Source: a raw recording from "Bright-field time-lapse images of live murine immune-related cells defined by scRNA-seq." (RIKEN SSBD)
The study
Single live mouse cells were filmed, then isolated by an automated cell picker and profiled by single-cell RNA sequencing, which gave each cell its type. One set covers three cell lines (T cell, leukemia, hematopoietic progenitor), apparently imaged as a mixture (inferred from the file name); another covers primary blood cells.

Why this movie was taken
It is one of many single-cell recordings linking appearance over time to a sequencing-defined type; this cell was assigned to the leukemia line. Greyscale transmitted light, one focal plane, Nikon Ti2-E inverted microscope, 20x objective; no fluorescent marker, and brightness is optical contrast that depends on focus. 30 frames, 1 min apart, 0 to 29 min. Single panel, 32 x 32 µm crop, enlarged 4x from 100 x 100 px (0.08 µm per pixel as shown), fixed contrast, no frames dropped or averaged. The crop is thought to be re-centred on the cell in each frame (inferred, may be imperfect), so travel across the dish cannot be read. Any other cell in view is of unknown type. No treatment or stimulus is recorded; medium, temperature and substrate are unknown. The recording may be uneventful.

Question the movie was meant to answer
No specific question is stated; what do this cell's shape, outline and internal texture look like over 29 min, and do they change?

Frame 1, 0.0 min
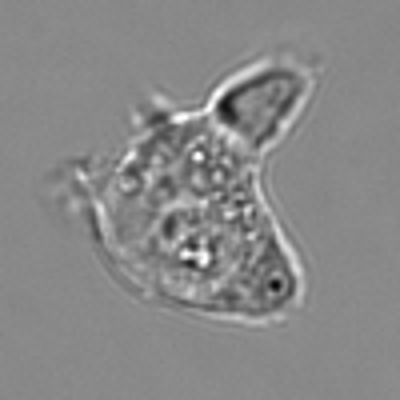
This is a single mouse leukemia-line cell, identified as such by its later RNA profile. In blood-lineage cells generally, an actin-myosin cortex beneath the membrane sets the outline: actin polymerisation pushes out thin lamellae, while myosin contraction can raise pressure and drive out blebs wherever the cortex is weak or detached. Inside, a nucleus shares the cytoplasm with mitochondria, lysosomes, vacuoles and lipid droplets, seen here only through differences in refractive index. With no recorded stimulus, the movie samples how this machinery behaves spontaneously, so that shape and texture can be linked to the cell's type.

The cell is polarised rather than round, with a body about 16 µm across. A smooth, organelle-poor lobe projects from one shoulder past a narrow neck; its clear interior suggests a large bleb or a blunt pseudopod that granules have not entered, and its later behaviour should help tell these apart. The concave, taut edge between lobe and opposite corner suggests tension between two extended or adherent points. Faint ruffles or small blebs fringe the other side. Granules and vesicles crowd the body, and a rounded region holding highly refractile material is probably the nucleus, though a large vacuole is possible. The intact, sharp outline suggests a living cell.

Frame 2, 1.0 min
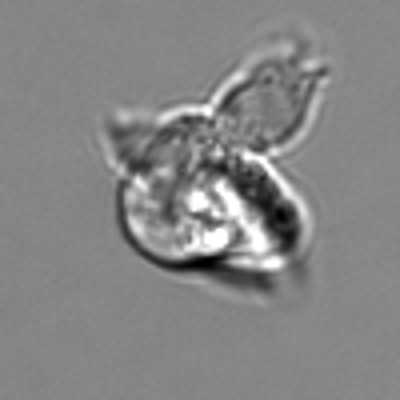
The cell has drawn its body in toward the lobe, probably as its actin-myosin cortex contracted and the far corner lost its hold. In one minute the body has become shorter and rounder. The faint fixed texture of the background shows that this was also travel: the lobe's tip advanced about 6 µm and the far corner, with its dark inclusion, was pulled after it by about 11 µm. The lobe therefore lay at the front and that corner at the rear. The once-concave edge now bulges outward, so the stretch between them has relaxed, and a defocused strip along the trailing side may be membrane left by the retraction. The harsh new contrast inside probably means that the body has thickened or tilted out of focus, so it does not show that the contents have changed, and the nucleus can no longer be identified securely.

The lobe has meanwhile broadened and lengthened slightly. Its tip now carries a ragged edge and a short spike, and fine granules have reached its base across a less distinct boundary. This favours an actin-driven pseudopod over a simple smooth bleb, though a bleb rebuilding its cortex remains possible. On the other shoulder, the small fringe has given way to a larger out-of-focus fold, probably a ruffle lifted off the substrate.

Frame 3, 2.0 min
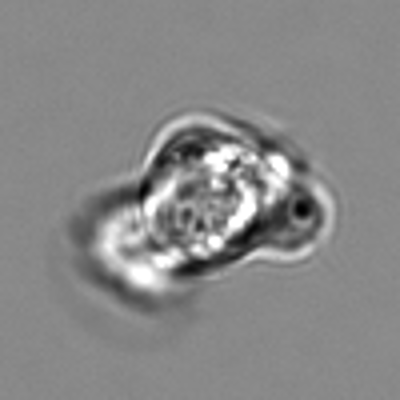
The cell has turned sharply and taken down its large lobe within a minute, so its front is short-lived. Set against the fixed background, the body has moved about 10 µm away from where the lobe stood, so the lobe was withdrawn and the body did not flow into it. The speed of loss fits a pseudopod or a bleb.

A smaller smooth lobe now projects at the trailing corner and holds a dark round inclusion, very probably the spot seen in that corner a minute ago. This lobe has itself moved about 6 µm with the cell, less than the body, so it was probably drawn out as the body pulled away and not pushed outward. A broad, smooth bulge caps the adjacent shoulder, while the opposite, leading end is thick and blurred, probably a protrusion lifted off the substrate.

Mid-body, a finely mottled oval about 8-9 µm across, bordered by refractile granules, is a better candidate for the nucleus than the bright region suggested at the start. Its emergence probably reflects the body shifting through focus rather than a nuclear change.

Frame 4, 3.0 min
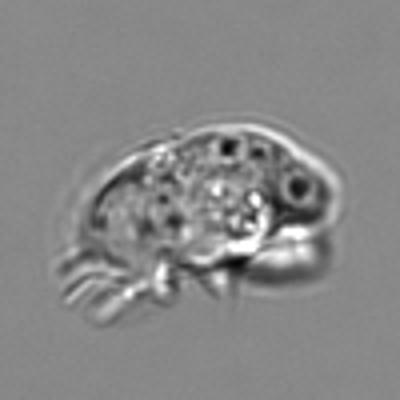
The cell has spread into a half-moon about 20 µm long, its bulges merging into one smooth, convex margin along its flank. Probably actin polymerisation extended this side while the cortex relaxed or gained adhesion. The softer internal contrast and the sharper far end, blurred a minute ago, fit a thinner body lying nearer the focal plane, though tilting could contribute.

Against the fixed background the cell has kept its heading, moving a further 6 µm away from its inclusion-bearing corner. The several finger-like folds, about 3-4 µm long, project from the leading end, so they are more likely ruffles of a forming front than pleats left by retraction. The smooth corner with the inclusion brings up the rear, and a thick, defocused fold beneath it may be surplus membrane there.

The dark inclusion persists in its corner, now ringed, and similar spots lie near the convex edge. They are probably vacuoles or lipid droplets brought into focus, not newly made. The supposed nucleus has lost its clear border, leaving only a bright crescent along one side, so its identification remains tentative.

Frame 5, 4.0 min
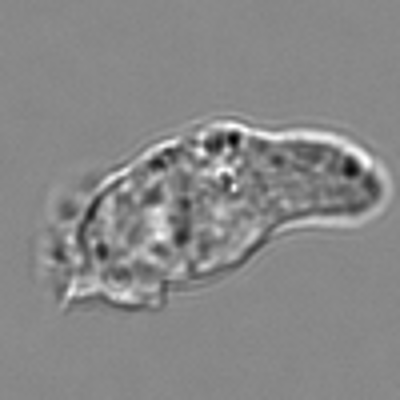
The cell is crawling with the inclusion-bearing corner at its rear, and has stretched to about 26 µm as its body advanced faster than its tail. Measured against the fixed background, the body moved about 13 µm in this minute and the inclusion about 9 µm the same way. The blunt arm, about 9 µm long and 7 µm wide, was therefore drawn out behind the body and did not push forward. Fine granular cytoplasm fills it, and the dark inclusion lies near its smooth tip. In migrating leukocytes a lamellipodium leads and a knob-like uropod trails (PMC2808253), and this shape and direction match that arrangement.

At the leading end, the fingers have given way to a short, angular edge with a pointed spike and blurred material beyond, probably thin or lifted membrane of the front, built by actin assembly. The thick fold beneath the rear corner is gone; it may have been smoothed out as the arm stretched, and such folds can supply surface for rapid extension.

The bright crescent has vanished too, so it was a poor guide to the nucleus.

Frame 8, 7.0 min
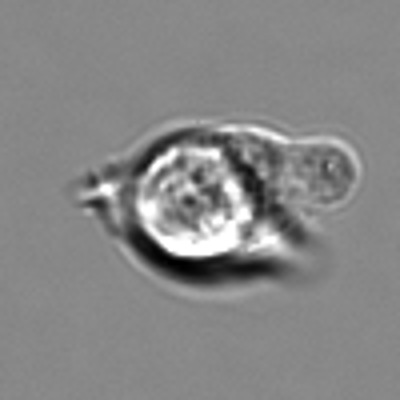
The cell kept travelling away from its inclusion-bearing arm, about 6-9 µm each minute, while its shape first branched and then, within the last minute, gathered into a thick, rounded body. At 5 min a deep cleft separated the arm from a second broad lobe on the leading side, with a thin, granule-poor lamella on the other side of the arm's base. By 6 min the cleft was shallower, probably as the arm was drawn in or cytoplasm filled the gap. Parts of the cell lay outside the view at both times, so its full spread cannot be measured.

The abrupt compaction probably reflects actin-myosin contraction together with loss of adhesion, as at 1 min. The blunt trailing lobe, about 6 µm long, stays finely granular, but its dark inclusion is no longer evident; a tiny ringed spot may be the same body at another focus. A tapered, bright strand lies opposite, on the leading side, so it is more likely remaining front membrane or an attachment there than a retraction tail. The bright 9 µm disc is probably the thickened body acting as a lens, so it does not identify the nucleus.

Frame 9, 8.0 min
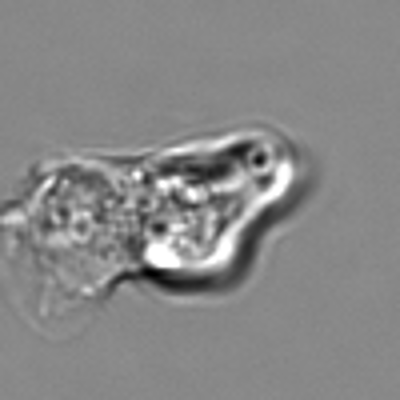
The cell has released its compaction within a minute and respread at its front, while its rear stayed where it was: the inclusion moved less than 2 µm against the fixed background, a pause in the earlier travel. The front, at the end that bore the bright strand, now reaches out of view, and the cell is at least 25 µm long. Its body there is flat, finely granular and sharply focused, and a faint, granule-free veil extends roughly 3-4 µm beyond it. The veil looks like a thin lamella, probably built by actin assembly as cortical tension fell and granular cytoplasm flowed in behind. The bright strand was therefore at a site of renewed protrusion, perhaps already attached there.

The trailing lobe has changed the other way: its thin, focused cytoplasm is now part of a thick-edged, blurred mass, probably contracted or lifted from the substrate. A dark, ringed inclusion is conspicuous again near its tip, supporting a focus change rather than loss of that body at 7 min. A slight waist joins the thick and flat halves.

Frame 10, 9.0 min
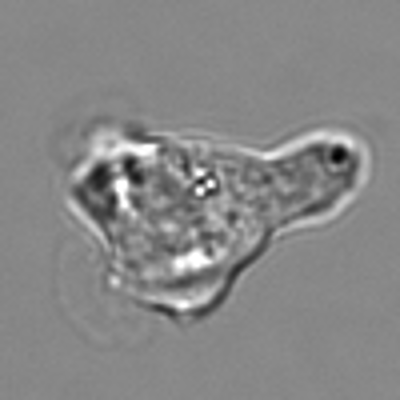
The cell has resumed its run away from the inclusion-bearing lobe, the body moving about 9 µm and the inclusion about 6 µm in the same direction. The lobe is again a blunt, finely granular arm, about 8 µm long, because the body pulled ahead of it; it trails and is not advancing. Its heavy defocused edge has thinned to a narrow rim, so the contraction or lifting there was brief, and the rear has settled back into focus. The dark inclusion again sits near the tip, consistent with one long-lived body carried in the tail.

The leading end is now angular, with coarse contrast suggesting thickened or folded cytoplasm, and the waist has filled into a broad, granular body, probably as contents moved up behind the front. Faint rounded outlines beyond that end could be thin membrane or out-of-focus blebs; lying on the leading side, they suit the lamella seen a minute ago. A tight cluster of refractile granules lies mid-body, but no nuclear border can be distinguished.

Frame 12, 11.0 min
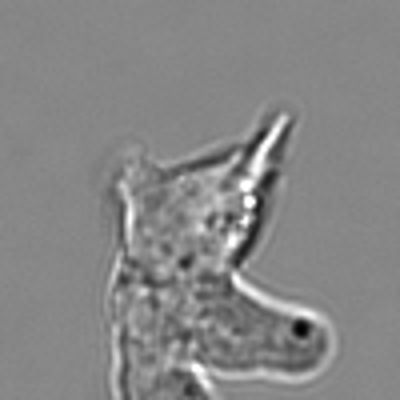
The cell first stretched along its line of travel, then branched. By 10 min it was about 28 µm long and had moved on another 9 µm, the inclusion-bearing arm trailing 7 µm behind it. Granular cytoplasm filled the arm's base, while the leading end bore folds and smooth, thick-edged bulges. That fits a front advancing faster than the rear is retracted.

By 11 min this single axis was lost. The arm, now about 8 µm long, keeps the dark inclusion at its tip, but has swung sideways and been pulled in: the inclusion moved about 17 µm, more than the body. A cleft separates the arm from a second granular extension that runs out of view. Local actin assembly or cortical weakening has probably opened this competing outlet. A touching neighbour is less likely, given the continuous granular cytoplasm, though not excluded.

On the other side of the arm's base, the cell edge draws into a tapered strand about 6 µm long, with refractile granules lined up below it. This is probably a tethered fibre or a pleated fold under tension.

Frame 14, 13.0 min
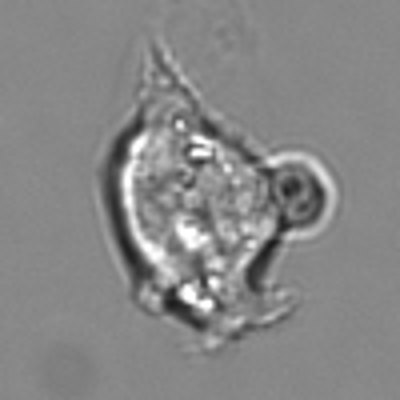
The cell exchanged one competing limb for another, then compacted within the last minute and stopped its run. By 12 min, the extension across the cleft had shrunk to pleated folds, while a broad granular limb spread where the tapered strand had been. That strand was therefore probably folded membrane that opened out, rather than the tethered fibre I suggested.

By 13 min, the limb had collapsed into a thick body about 13 µm wide, leaving a ragged spike at one end and crumpled folds at the other. The body's centre has also stepped back about 6 µm toward the inclusion-bearing arm, the first reversal since the run began. Actin-myosin contraction with partial loss of adhesion at the front probably drew the cytoplasm in faster than surface membrane could be removed. The recurring arm shortened to a round, pinched lobe about 5 µm across, perhaps sustained by pressure like a bleb. Similar compactions at about 1 and 7 min, which accompanied a turn and a pause, hint at a contraction cycle, but three are too few to establish a rhythm.

Several dark bodies in the limb at 12 min and two in the lobe now weaken my claim of tracking one inclusion.

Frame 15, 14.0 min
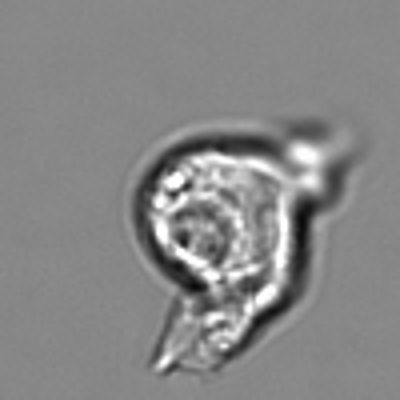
The cell has continued the compaction begun at 13 min, rounding most of its cytoplasm into a thick, smooth-edged body about 12-14 µm across and confining its spread part to a short, flat tail. It is also still backing up, the centre shifting about 13 µm further back along its earlier route. Cortical contraction and further loss of adhesion at the old front probably caused this; the ragged spike is gone and the margin there is convex.

The tail, about 7 µm long, has straight sides and a sharp outer corner. That corner lies within about 5 µm of where the crumpled folds were, while the body has moved off, so the folds were probably held by remaining attachments and stretched under tension.

The pinched lobe is no longer distinct. A heavily blurred knob on the shoulder facing the new movement may be that lobe lifted out of focus, or a new bleb.

Inside, granules border a round, mottled region about 6-7 µm wide, holding two dark spots. It could be the nucleus with nucleoli, but the lobe also held two dark bodies, so a retracted or overlapping lobe, or a vacuole, remains possible.

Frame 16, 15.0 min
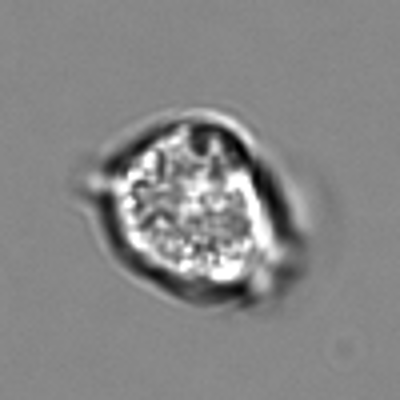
The cell has completed the compaction that began at 13 min, drawing nearly all its cytoplasm into one thick, blunt-cornered oval about 12-14 µm across. Its backward step has ended: the body has moved about 8 µm toward its flat tail and now covers the place where the tail was anchored. The tail was therefore more likely shortened or covered as the body was pulled to it than released from the substrate. Cortical contraction probably continued meanwhile. The continuous heavy rim fits a body that is now thick all round, with little spread cytoplasm left. Unlike the 7 min compaction, which reversed within a minute, this one has progressed over about two minutes.

Small blurred knobs, roughly 2-3 µm across, remain at opposite corners. They could be retracted protrusions holding surplus membrane or small blebs; one may be the earlier shoulder knob if the cell rotated. A dark body sits against the rim on the side away from the tail site.

Coarse granular contrast now fills the interior, probably from crowded organelles overlapping in a thicker body and a changed focal level. The round region with two dark spots can no longer be recognised, so its reading as a nucleus gains no support.

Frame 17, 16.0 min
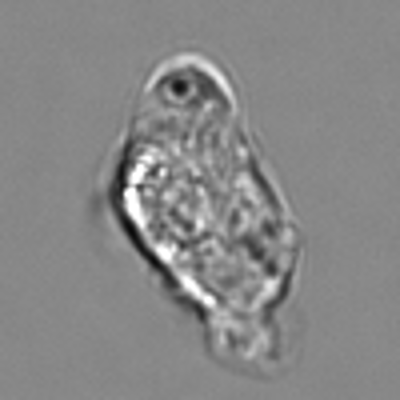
The cell has ended its compaction by throwing out a single new front and setting off at roughly a right angle to its first run. Within a minute it has stretched from a blunt oval to about 25 µm long. Against the fixed background nearly all of this came from one end, which advanced about 18 µm, while the opposite end was drawn after it by about 6 µm. Cortical contraction probably kept the contents under pressure until the cortex yielded or actin assembly took over on that side. The heavy rim has faded at both ends but persists along one flank, so the cell has flattened unevenly.

The leading end carries a necked, granular lobe about 5 µm wide, with a faint veil beyond it, probably thin membrane. It lies near one of the earlier knobs, which may have stored the membrane it needed.

The trailing end is the smooth, round-tipped lobe, about 8 µm wide. Its broad base runs into the granular body without a neck, and a dark, ringed inclusion again sits near its tip, where a dark spot lay a minute ago. Position and contents match the earlier trailing arm, though the inclusion's identity remains unproven.

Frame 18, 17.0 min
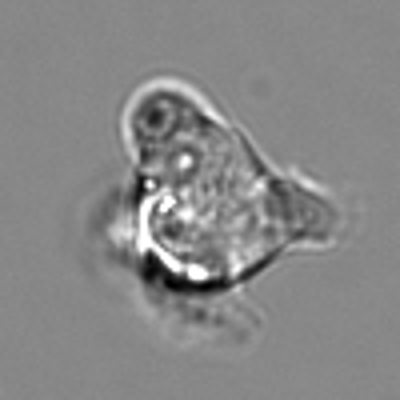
The cell continues its new run, moving about 10 µm, and has shortened by pulling its rear in: the inclusion-bearing lobe moved about 12 µm in the direction of travel. The focused cell is now about 17 µm long, from the tip of this trailing lobe to a thick, rounded leading margin. The heavy, curved rim there suggests a steep margin, probably rounded by cortical contraction. Blurred folds reach roughly 5 µm beyond it, so they lie ahead of the body and are probably ruffles or a lifted protrusion of the front.

A flat arm, about 5 µm long, opens on one flank. It has a flared end and concave flanks, suggesting tension toward an attached edge. It lies level with the earlier necked lobe, a few micrometres to its side, so it may be that lobe still held to the substrate, or a fresh actin-driven protrusion.

The trailing lobe keeps a dark inclusion, now softer and multiply ringed, and a bright, dark-ringed body appears close by. Probably these are similar droplets or vacuoles on opposite sides of focus, so contrast alone is a poor way to track one inclusion.

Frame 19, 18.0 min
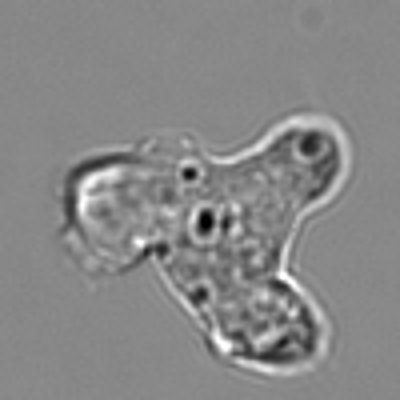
The cell has respread into a three-limbed form about 23 µm across as it moves on by about 8 µm, with two broad lobes and one end that stays thick. Its cortex probably relaxed on two sides as actin assembly and pressure-driven flow filled the lobes; the fine granules reaching both tips support inflow. The smooth, concave margins between limbs suggest cortical tension stretched across them.

Inclusion-bearing lobe, second arm and thick end keep the same cyclic order as a minute ago. The flat, flared arm may therefore have swelled into the coarsely granular lobe, about 8 µm wide, as the whole cell rotated, with the trailing lobe swinging about 11 µm. Remaking the limbs cannot be excluded, since that lobe now stands near where the flat arm was. The heavy rim now confines itself to the thick end, and a clear, granule-free flap beside it is probably thin membrane or a shallow bleb.

At least four dark bodies are visible at once, one in the lobe tip and others through the body. These are probably droplets or vacuoles, including those that looked bright at 17 min. The inclusion is one of several, so it marks the trailing lobe only together with that lobe's smooth shape and rear position.

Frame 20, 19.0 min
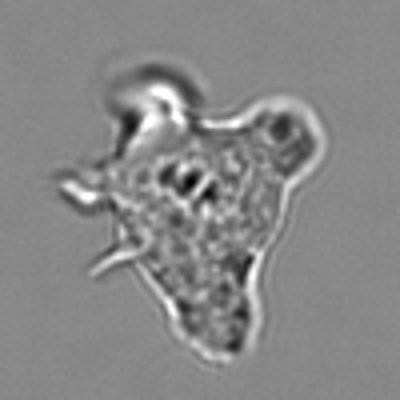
The cell has slowed, moving only about 4 µm, while it draws in its thick end and keeps both lobes, becoming a broad, flat triangle about 23 µm long. Contraction at the thick end probably drove cytoplasm into the rest of the cell, and even, fine granules now fill most of the body. Where the heavy, rounded rim was, three remnants remain: a blurred knob, a short fold and a thin spike about 4-5 µm long. They suggest surplus membrane pleating as volume left; the spike could also be a retraction fibre, and the knob may be the former clear flap lifted from the substrate. This crumpled side flanks the line of travel, so it is not simply the rear.

The lobes did not grow equally. The inclusion-bearing one, still trailing, is shorter and rounder, while the other, on the leading side, has narrowed to a blunt taper. The margin between them is less concave, so cytoplasm probably filled that gap.

Three dark bodies now sit in a close row mid-body, where an isolated one lay about 4 µm from a pair. If they are the same bodies, internal flow has gathered them, although focus changes could also reveal different ones.

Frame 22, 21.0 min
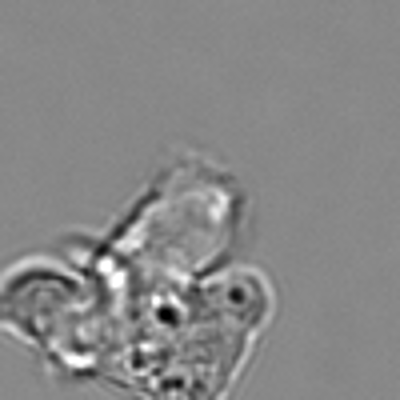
The cell has changed heading again, turning its crumpled side into its most active one. By 20 min it had moved only about 3 µm; the granular taper had been drawn in to a broad convex margin with a folded corner, probably by cortical contraction, while faint, ruffled membrane spread beside a blurred fold on the crumpled side.

By 21 min it was travelling again, about 8 µm in the minute. A blunt flap about 8 µm wide and 10 µm long stands there, with a fainter veil beyond it, and another broad lobe extends on the leading side, running out of view. The flap's soft edges beside the sharply focused inclusion-bearing lobe suggest a ruffle or pseudopod lifted above the substrate; an overlapping neighbour is less likely. The folds I called surplus membrane may have supplied it, or were already ruffling.

The inclusion-bearing lobe persists throughout. It is not anchored, since it moved about 5 and then 11 µm with the cell, opposite the direction of advance, as a retracting rear would. One prominent dark body replaces the row of three mid-body, with others elsewhere in the cell, so the gathering I proposed was transient or a focus effect.

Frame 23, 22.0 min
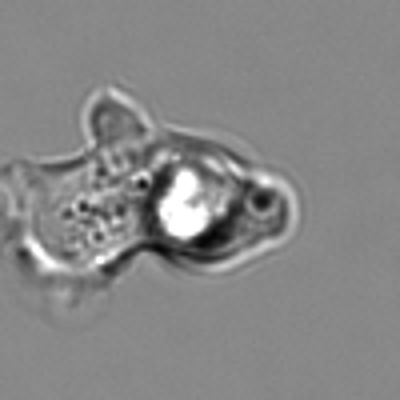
The cell has made one of its fastest advances, the inclusion-bearing rear moving about 14 µm in the minute behind a flat, granular leading sheet. The cell reaches at least 24 µm and runs out of view at the front. Its thickness is gathered into a hump just ahead of the trailing lobe. Cortical contraction around the hump probably pushed cytoplasm forward and pulled the rear in, as actin assembly or adhesion held the sheet flat. Fine granules and small dark bodies crowd the sheet near the hump, with a clearer zone toward its outer edge.

The hump's intense bright centre, within a dark surround about 8 µm wide, suggests a lens effect like the 7 min disc. A bulging nucleus could contribute, but so could folded cytoplasm, and no nuclear border is visible.

The defocused flap has gone. A sharp, pointed, granule-poor lobe about 5 µm wide now lies between sheet and inclusion-bearing lobe, the same order as before, so the flap may have shrunk and settled into focus, or been replaced. A faint rounded veil beside the sheet is probably thin membrane or a defocused bleb.

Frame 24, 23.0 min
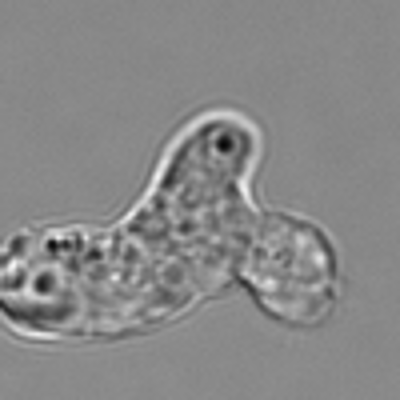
The cell has flattened its hump within a minute and swung its body to a new heading, redistributing the cytoplasm into a three-limbed form at least 27 µm long that runs out of view. The inclusion moved about 9 µm, while the visible body shifted sideways by roughly 15 µm or more, so the cell turned about its rear. Cortical tension in the hump probably fell, letting contents flow out while actin assembly or adhesion held the limbs spread. Granules and small vesicles now fill the former hump, and its intense bright centre has gone, which supports a lens effect of thickness; no nuclear border appears in the flattened body.

The inclusion-bearing arm is now about 9 µm long, with a smooth, taut outline and fine granules reaching well into it. Beside it, a rounded lobe about 7 by 9 µm meets the body at a sharp notch. Its granular interior suits a cytoplasm-filled pseudopod or a mature bleb, although its different edge contrast leaves a lifted fold or overlapping neighbour possible. Which earlier limb this lobe came from is unclear.

The far end keeps a heavy rim and several dark bodies, so thickness may have shifted there.

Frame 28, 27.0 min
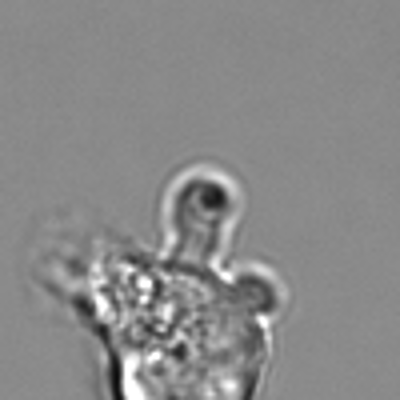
The cell kept its inclusion-bearing arm through all four minutes while repeatedly rebuilding the body ahead of it. The neighbouring rounded lobe was gone by 24 min, and by 25 min the body was a thick, heavy-rimmed mass with a separate lobe full of refractile granules, probably squeezed there by cortical contraction. By 26 min, a smooth bulge and a broad, curved veil flanked the arm. Both have now given way to blurred, ruffle-like membrane on one shoulder and a smooth bud about 3-4 µm wide on the other, possibly a bleb.

The arm has narrowed from about 7 to 4-5 µm and lost most of its granules, so cytoplasm probably drained into the body. The dark inclusion stays at its tip in every frame, making one body likely over this stretch. Against the fixed background the arm is no anchor: its tip moved about 6-14 µm each minute, and the body led it away from the tip. A slender, lasting knob dragged behind a restless body is what a uropod, the leukocyte's rear tail, would look like. In dendritic cells lysosomes gather at the uropod (PMC8184920), so the inclusion could be an endolysosomal vacuole, though a lipid droplet would look much the same.

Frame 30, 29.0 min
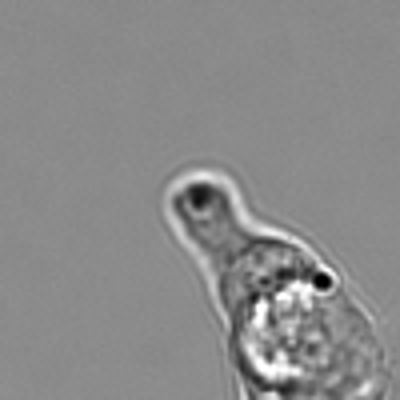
The cell has given up its side protrusions and streamlined into a tapered body that leads the inclusion-bearing arm. By 28 min the ruffles and the bud were gone, and a thick, heavy-rimmed body had formed, probably through cortical contraction that resorbed or smoothed out surplus membrane. By 29 min the arm's neck had widened into a taut, nearly clear sleeve around the granular mass, as if organelles had withdrawn while the membrane stayed stretched.

The uropod reading is strengthened: the arm tip looks still only because the view follows it, while the fixed background shows that it moved about 5 and then 9 µm, drawn after the body. The leading end lies out of view, so the front cannot be described. The tip inclusion persists. A second dark body, about 1.5 µm wide, now sits at the flank near earlier bright patches, probably a droplet or vacuole changing focus. The bright-edged central region is not a secure nucleus.

Over 29 min, the cell remodelled repeatedly without settling on one shape, yet it ended about 110 µm from its start and mostly kept the same smooth lobe behind.

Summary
This leukemia-line cell is a fast amoeboid crawler. The faint fixed texture of the background, which slides through the re-centred view, shows that it ended about 110 µm from its start, moving roughly 9 µm per minute with turns and one reversal. For most of that time a smooth lobe with a dark inclusion at its tip formed the rear, like a leukocyte uropod, while flat sheets, folds, ruffles and veils formed ahead. Its cortex probably contracts to pull in the rear and raise pressure, while actin assembly and adhesion decide where the front spreads. No molecule was labelled, so this mechanism is inferred from shape and movement.

The cell began with a clear lobe at its front (0-1 min), turned at 2 min and stretched to about 26 µm by 4 min as it ran. It gathered into a thick body at 7 min, paused while its front respread at 8 min, then ran on and branched at 11-12 min. It compacted at 13-15 min, backing up nearly 20 µm by 14 min, and from 16 min threw out one new front at about a right angle to its first run. It slowed as a flat, three-cornered form at 19-20 min, advanced fast at 22 min and swung to a new heading at 23 min. From 24 to 29 min it dragged its inclusion-tipped arm behind a body that thickened and reshaped. Its outline remained intact, with no visible sign of lysis or division.

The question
The movie answers clearly that the shape and outline change, and only partly what the texture means. The outline shifts between lobed and polarised (0 min), thick and rounded with a lobe or tail (7, 14 min), flat and triangular (19 min) and tapered (29 min), often within a minute. These are largely the stages of crawling, pausing and turning. The interior holds granules, refractile vesicles and dark bodies, finely granular when the cell is flat and harshly contrasted when thick. Much of that difference probably reflects thickness and focus, so real changes in contents cannot be separated. No nucleus was identified securely. The full outline is missing in several frames, including 29 min. Three other cells of this line in the same dataset differ: two polarise with a blunt knob opposite a ragged or folded margin, and one stays rounded and almost in place. So crawling is not a constant mark of the type.

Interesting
1. Compaction coincides with interrupted travel: a sharp turn after 1 min, a pause at 7-8 min, and a reversal followed by a right-angle turn at 13-16 min. Myosin pulses that collapse the front could force the cell to choose a new one. The timing is clear; the cause is not, and a rhythm is not established. Filming at intervals of seconds, with myosin and actin reporters and myosin or ROCK inhibition, would test it.

2. A smooth, inclusion-tipped lobe lies at the rear in most frames, blurred or unclear at 14-15 min, and is slender and distinct from 24 to 29 min. Rear position supports a uropod; whether it is the same structure throughout, and whether the inclusion is an endolysosome, is uncertain. In dendritic cells lysosomes gather at the uropod (PMC8184920). Ezrin or CD44 labelling with a lysosome or lipid dye would test both.

3. Granules are absent from some protrusions (the leading lobe at 0 min, the sleeve beside the tail at 29 min) but fill others (7, 19 min). At the front, clear ones may be young blebs or contain an actin mesh that excludes organelles; at the rear, stretched membrane emptied of cytoplasm is another possibility. The difference is visible, its cause uncertain. Fast confocal imaging of membrane, actin and organelles would distinguish these.

